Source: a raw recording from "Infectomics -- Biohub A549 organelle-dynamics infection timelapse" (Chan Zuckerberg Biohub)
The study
Live A549 human lung adenocarcinoma cells carrying a fluorescent organelle reporter are imaged over time on the Mantis label-free and light-sheet microscope, either uninfected or given Zika or dengue virus.

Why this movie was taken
It is one of many fields in a collection that follows organelles during infection, and was not chosen for what it shows. This field is from well C4, dengue virus at MOI 5. Top panel: fluorescence, green = SEC61B (endoplasmic reticulum), magenta = mCherry viral infection sensor. From general knowledge, not the record, such sensors are anchored in the ER and move into the nucleus once the viral protease cuts them. Bottom panel: label-free phase of the same field, one plane. 50 frames, 30 min apart, from 4 to 28.5 h after infection (taking the archive's 'hours post perturbation' as the first frame); 0.170 µm per pixel. Frames 43-44 are empty in the archive and shown black. Fluorescence is a projection that may not span the whole cell depth, at gamma 0.7 and fixed contrast; the brightest parts can saturate. Bleaching, drift and focus are uncorrected. Other fields of this well may overlap.

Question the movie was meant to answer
Do the ER marker, the sensor signal and the cells' appearance change over time after dengue virus is added, and if so when and in which cells?

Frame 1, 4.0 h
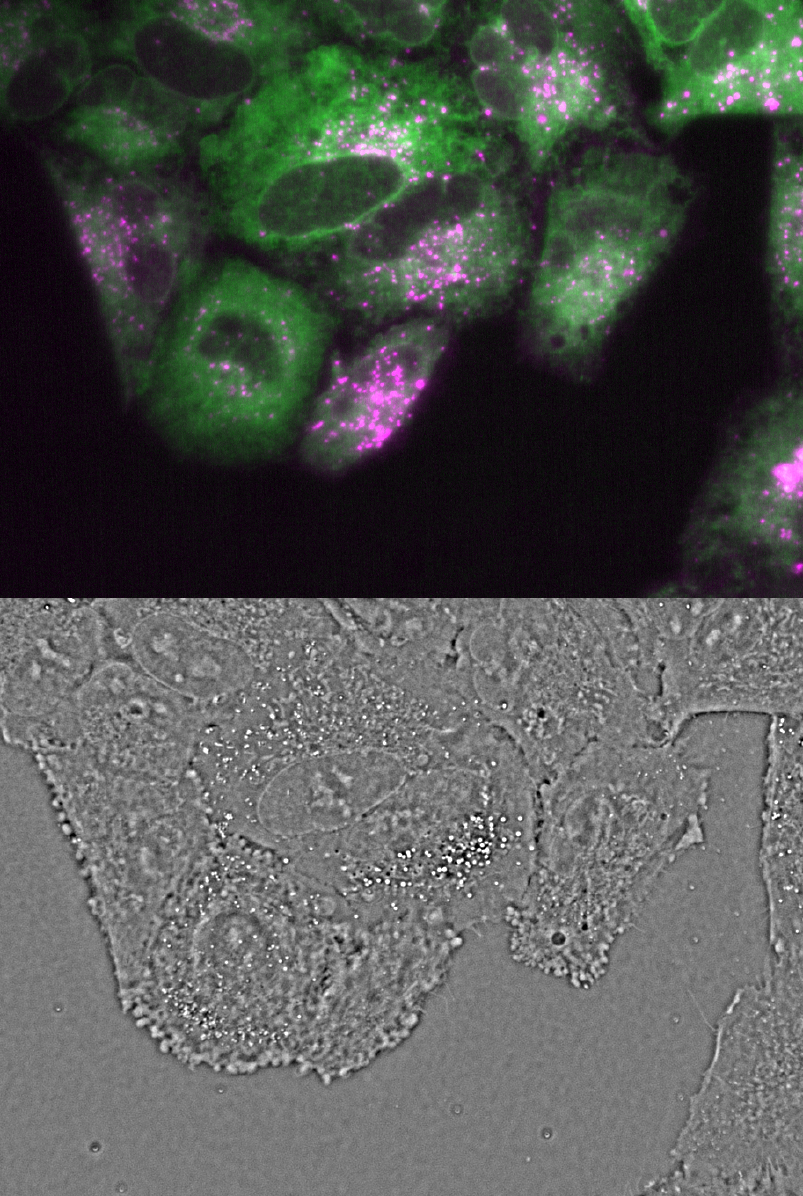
These A549 lung epithelial cells form a cohesive island with free edges, and their endoplasmic reticulum (ER) is what dengue virus will exploit. SEC61B belongs to the translocon, through which new secretory and membrane proteins enter the ER, and here it fills the cytoplasm and outlines the nuclear envelope, with expression varying severalfold between neighbours. From other work, dengue enters by endocytosis, its RNA is translated at the ER into one polyprotein that the viral NS2B-NS3 protease helps cut, and the genome is copied in pockets of remodelled ER membrane. The same protease should release the sensor into the nucleus, so nuclear mCherry would mark an infected cell.

At 4 h no cell clearly shows that. Nuclei are dark against the cytoplasm, and the sensor sits mostly in puncta beside them, dense in the small cell at the lower edge and sparse in others. These are probably lysosomes holding acid-resistant mCherry, or sensor aggregates, rather than viral structures. The cells look healthy: they are spread, with smooth nuclear outlines and distinct nucleoli in phase, small rounded protrusions along free margins, and refractile granules, possibly lipid droplets, crowding some cytoplasms. Infection may have begun, but too little protease would yet exist to report it.

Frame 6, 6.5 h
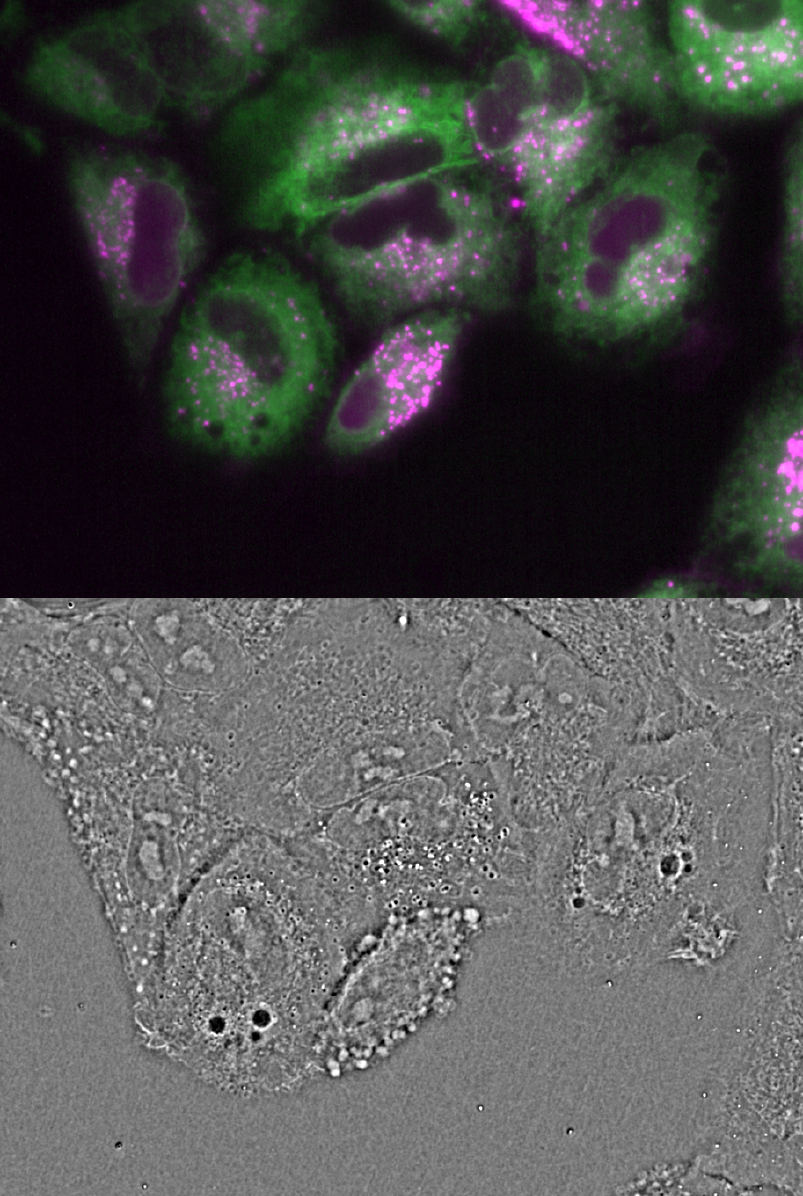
The island's edge cells are remodelling their margins and probably drinking in fluid. The rounded cell at the lower edge loses its fringe of small protrusions and flattens, throwing up a ruffle at 6.0 h. By 6.5 h it holds large vacuoles that are dark in phase and exclude SEC61B, so they are probably fluid-filled macropinosomes. The cell to its right also ruffles, gains similar vacuoles and spreads a thin sheet into the gap. The small cell beside them stays compact and knobbly. Macropinocytosis is common in cultured cells, so this need not reflect dengue.

A faint, diffuse mCherry signal now sits in several nuclei, clearest in the right-hand spreading cell, where it builds from about 5 h, and in the left-edge and small cells. Released sensor would look like this, but it is early and weak: changing focus or background cleavage could also explain it. Puncta remain beside the nuclei, and the ER shows no clear reorganisation.

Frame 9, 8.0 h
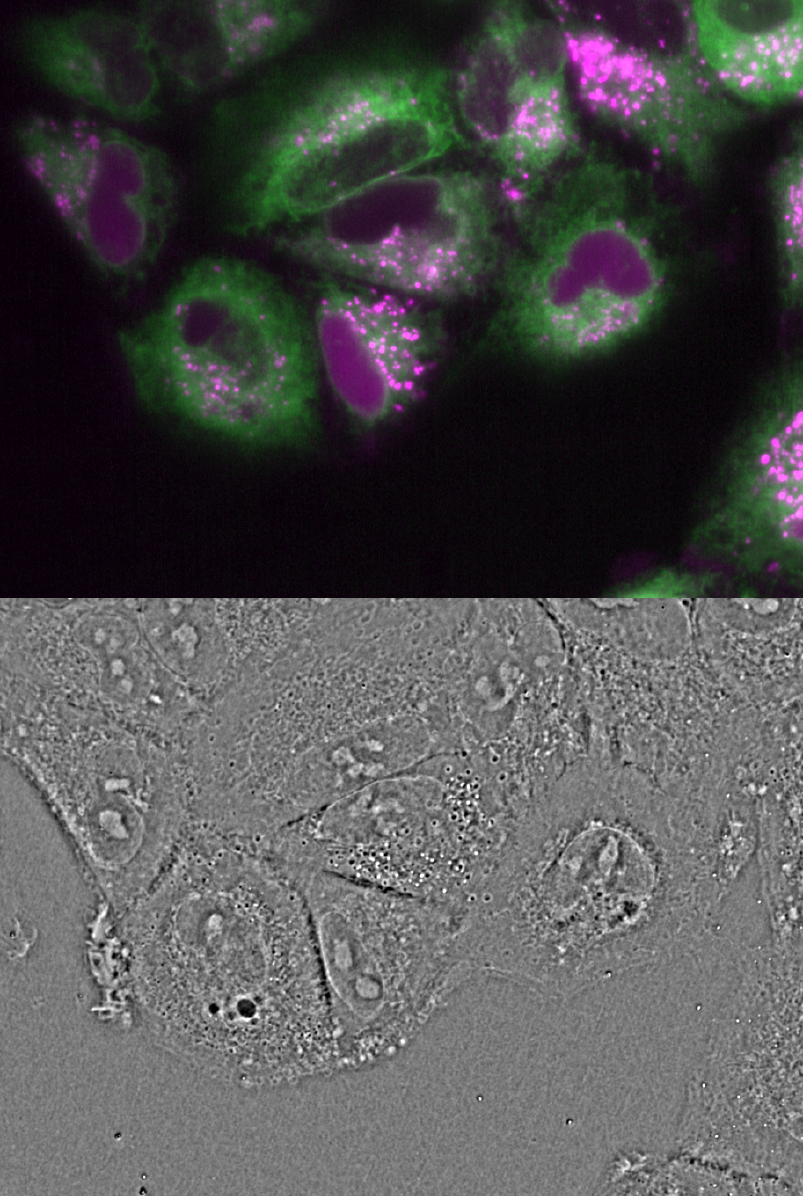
The dengue protease is probably now active in at least two cells, because mCherry keeps building inside their nuclei. The right-hand spreading cell's nuclear signal has roughly doubled since 4.5 h and the small cell's has risen by about 70% since 6.5 h; the left-edge cell follows more weakly, up by about a quarter. The signal persists through a focus shift at 7.0 h while the two adjoining central cells keep much darker nuclei, so focus alone now looks an unlikely cause. Uninfected cells carrying the same sensor keep nuclei darker than their cytoplasm, so background cleavage is unlikely to explain the rise. The different timing could reflect how much virus each cell received or how much sensor it makes.

The small cell also drops its knobbly surface between 7.0 and 7.5 h and spreads against its rounded neighbour. Its nucleus broadens, yet nuclear mCherry brightens, so flattening is not simply concentrating the signal. The neighbour briefly becomes knobbly at 7.5 h and smooths again, so this looks like ordinary edge remodelling. Its SEC61B, like the other cells', shows no clear ER reorganisation; the small cell's dimmer ER probably reflects thinning.

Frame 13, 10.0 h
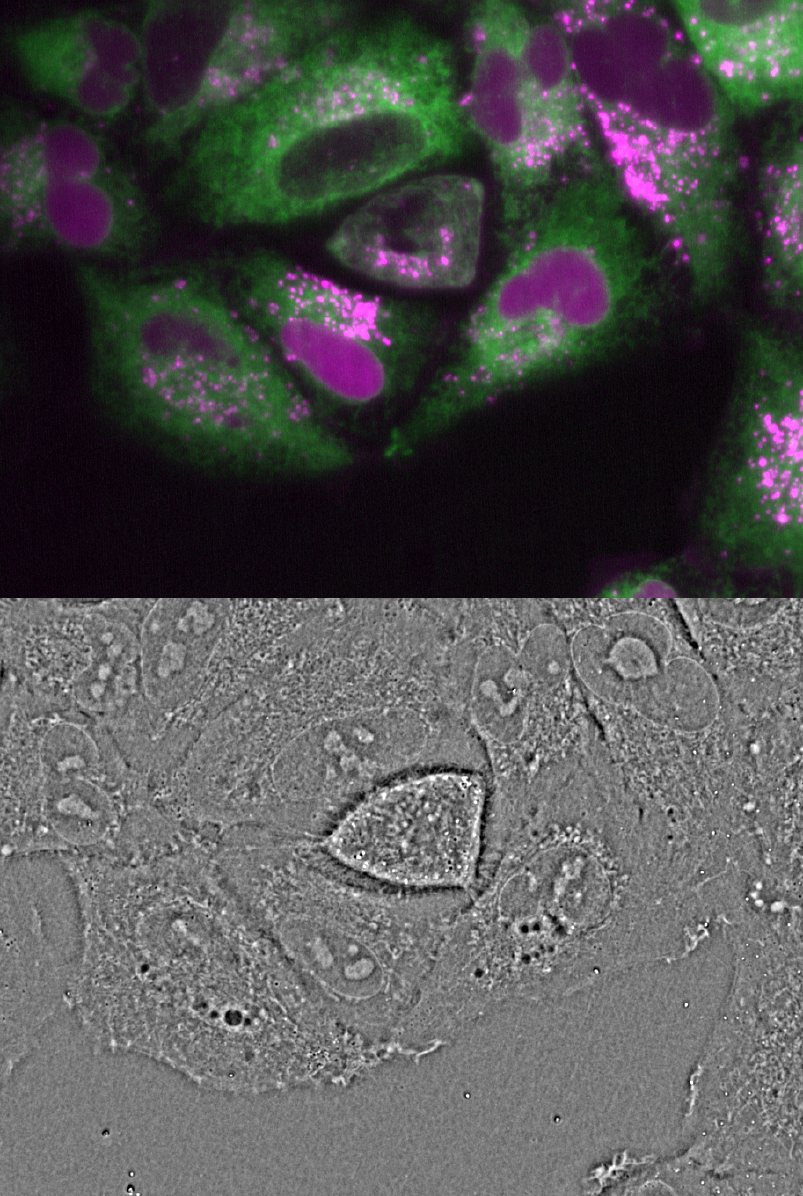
The lower central, granule-rich cell has probably entered mitosis. It is still flat with nucleoli at 9.5 h, but by 10.0 h it has contracted into a thick, bright-edged wedge, with thin fibres still tethering it to the substrate. Its smooth nuclear outline and nucleoli are gone, and SEC61B now surrounds an irregular dark area flanked by puncta, as expected if the nuclear envelope has broken down and the ER is excluded from chromosomes. No metaphase plate is resolved, so stress-induced contraction or early death remains possible; the next frames should decide.

Nuclear mCherry stays strong in the small, right-hand and left-edge cells and is clearer in several cells along the upper margin, consistent with spreading protease activity. The upper central cell's nucleus stays dark and the lower-left cell's dim, so the response remains uneven. Meanwhile the right-hand and lower-left cells extend toward each other beneath the small cell, narrowing its free edge, and the small cell's puncta gather beside its turning nucleus. Interphase ER shows no clear reorganisation.

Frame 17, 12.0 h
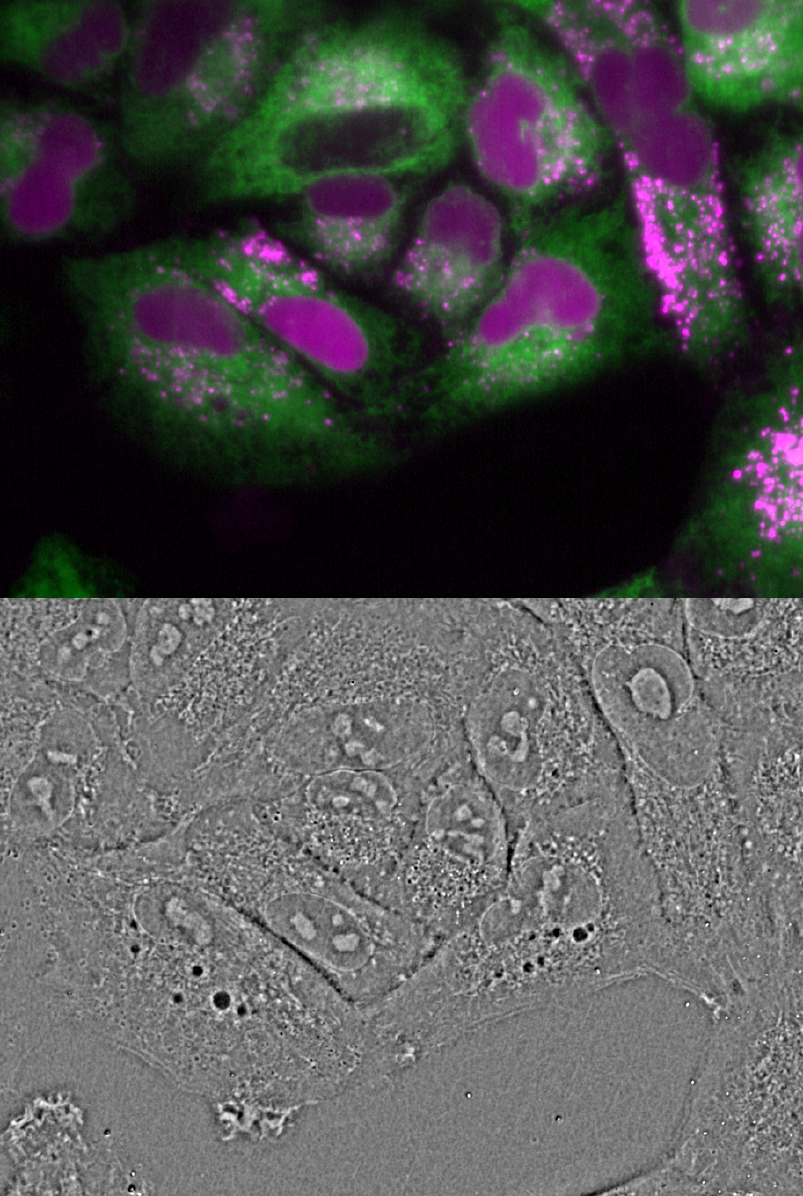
The contracted cell was in mitosis: by 10.5 h it has completed anaphase and split into two rounded daughters, each with dark chromosome areas excluding SEC61B and its own share of puncta. This settles the earlier doubt about death, and shows that the cell could still divide 10 h after virus was added. By 11.0 h the daughters have flattened and rebuilt nuclei within the ER; by 12.0 h their nucleoli are distinct.

Both new nuclei hold diffuse mCherry as soon as they are resolved, whereas the mother's nucleus had only begun to brighten by 9.5 h. Released sensor probably mixed through the mitotic cell and was imported as the envelopes closed. Division by itself is a weak explanation, because a sensor-rich uninfected cell produced daughters whose nuclei stayed far dimmer than their cytoplasm, whereas here they soon match it. Viral cleavage shortly before or during division fits better.

The lower-left nucleus also brightens progressively, joining the probable responders, while the upper central nucleus stays dark despite abundant SEC61B. The lower-left and right-hand cells have met beneath the small cell, enclosing it. Interphase ER still shows no clear reorganisation.

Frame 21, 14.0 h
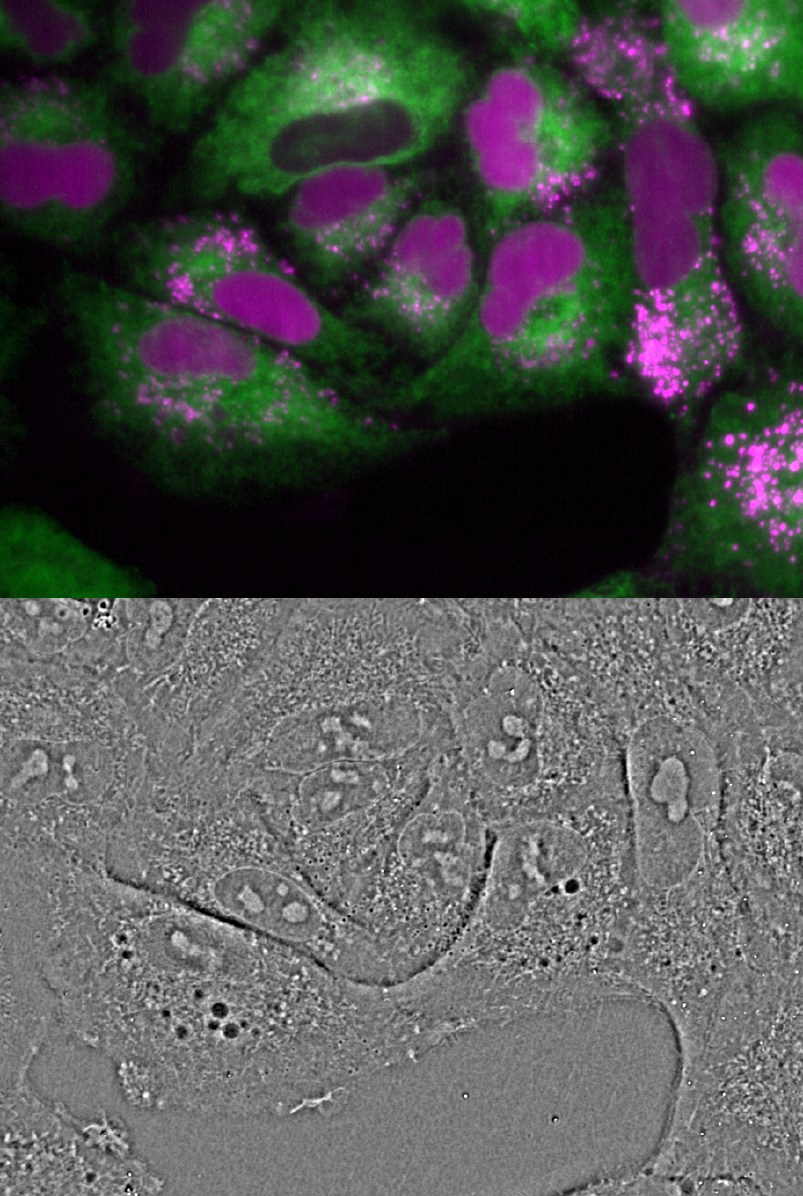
The two daughter cells keep loading mCherry into their nuclei, which brighten further from 12.0 to 14.0 h as the cells respread. A one-time mixing during mitosis should have levelled off, so continuing cleavage, probably by dengue protease, now looks more likely, though late import of already released sensor would also fit. The cell above and to their right brightens too. The upper central nucleus lags well behind, only beginning to rise (by about 30% from 12.0 to 14.0 h). Its cytoplasm carries as much sensor as its neighbours', so scarcity of sensor is an unlikely reason; a later infection or slower protease build-up is more probable, but so small a rise is not yet proof.

The elongated cell at the right is migrating or being squeezed toward the gap: its long, notched nucleus slides roughly 14 µm in 2 h and crowds its puncta into the leading end. Neighbouring sheets also narrow the gap, and the lower-left cell keeps ruffling and retains its vacuoles, so motility continues alongside the sensor response.

SEC61B forms a bright patch in the nuclear indentation of the right-hand spreading cell, but it was present at 12.0 h and faded in between, so it is not yet convincing ER remodelling.

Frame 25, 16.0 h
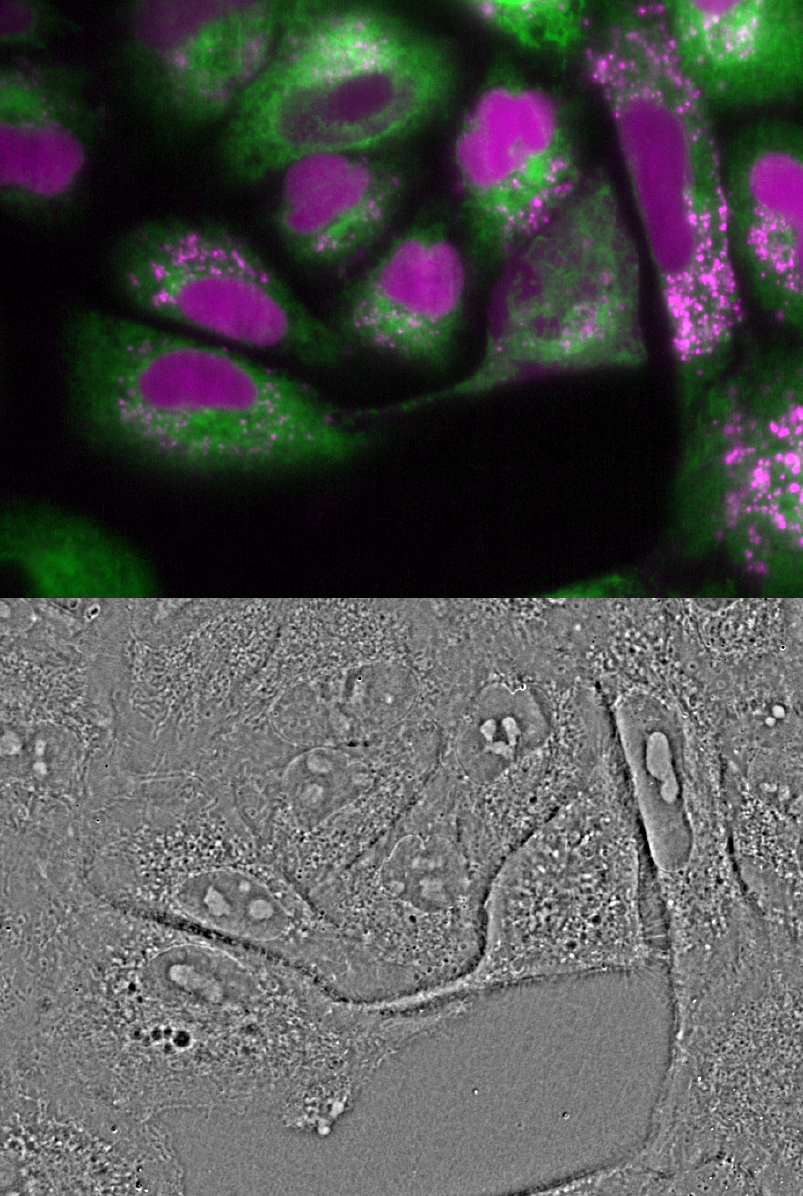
The right-hand spreading cell, one of the first probable responders, has probably entered mitosis. Its nucleus is intact and mCherry-filled at 15.5 h; by 16.0 h the cell has contracted into a thick wedge, still tethered by thin fibres, and its nuclear outline and nucleoli are gone. The concentrated nuclear mCherry has dispersed too, as expected when envelope breakdown lets released sensor mix with cytoplasm, so this loss does not mean protease activity stopped. SEC61B forms a coarse network around irregular dark areas, which fits mitotic ER but not yet a virus-specific change. The earlier dividing cell looked the same at 10.0 h, but no plate is resolved, so contraction before death remains possible.

The lower-left nucleus brightens steadily, and both daughters' nuclei brighten further, consistent with continued cleavage. The upper central cell is now a late responder: its nuclear mCherry climbs at each step from 14.0 h, reaching nearly twice that level by 16.0 h, and most of the rise comes before the focus change. SEC61B over the nucleus does not rise with it, so this is not blur from the surrounding ER. The elongated cell's nucleus narrows as its neighbour contracts, and its puncta spread along its flank.

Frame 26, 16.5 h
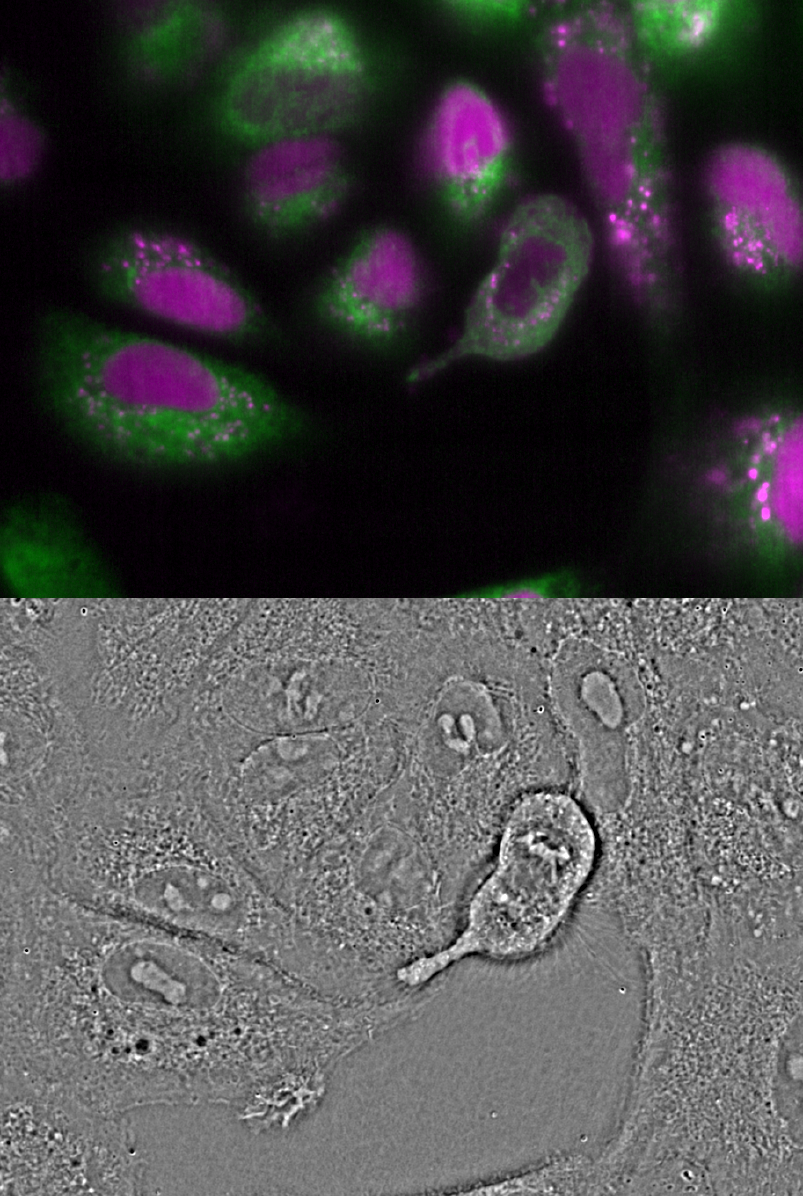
The right-hand spreading cell is almost certainly in mitosis, probably prometaphase or metaphase. It has rounded from a wedge into a smooth, thick ovoid, leaving a tapered tail and fine retraction fibres on the substrate, without the blebbing or fragmentation expected of apoptosis. SEC61B now rings one central clearing, bordered by puncta, as mitotic ER does when the spindle and chromosomes exclude it. Irregular bright bars in phase are probably condensed chromosomes, but no plate or separation is clear. Faint mCherry fills the clearing, so released sensor probably remains in this ER-free space. The ER rearrangement is thus mitotic, not evidence of dengue remodelling.

As this cell pulls away, the elongated neighbour's nucleus broadens and slides back from the gap, suggesting that crowding had been squeezing it. The lower-left cell throws up a larger ruffle. The upper central nucleus looks dimmer, but the fluorescence blurs at 16.5 h and that cell's own ER signal falls about as much, so its sensor has probably not left the nucleus.

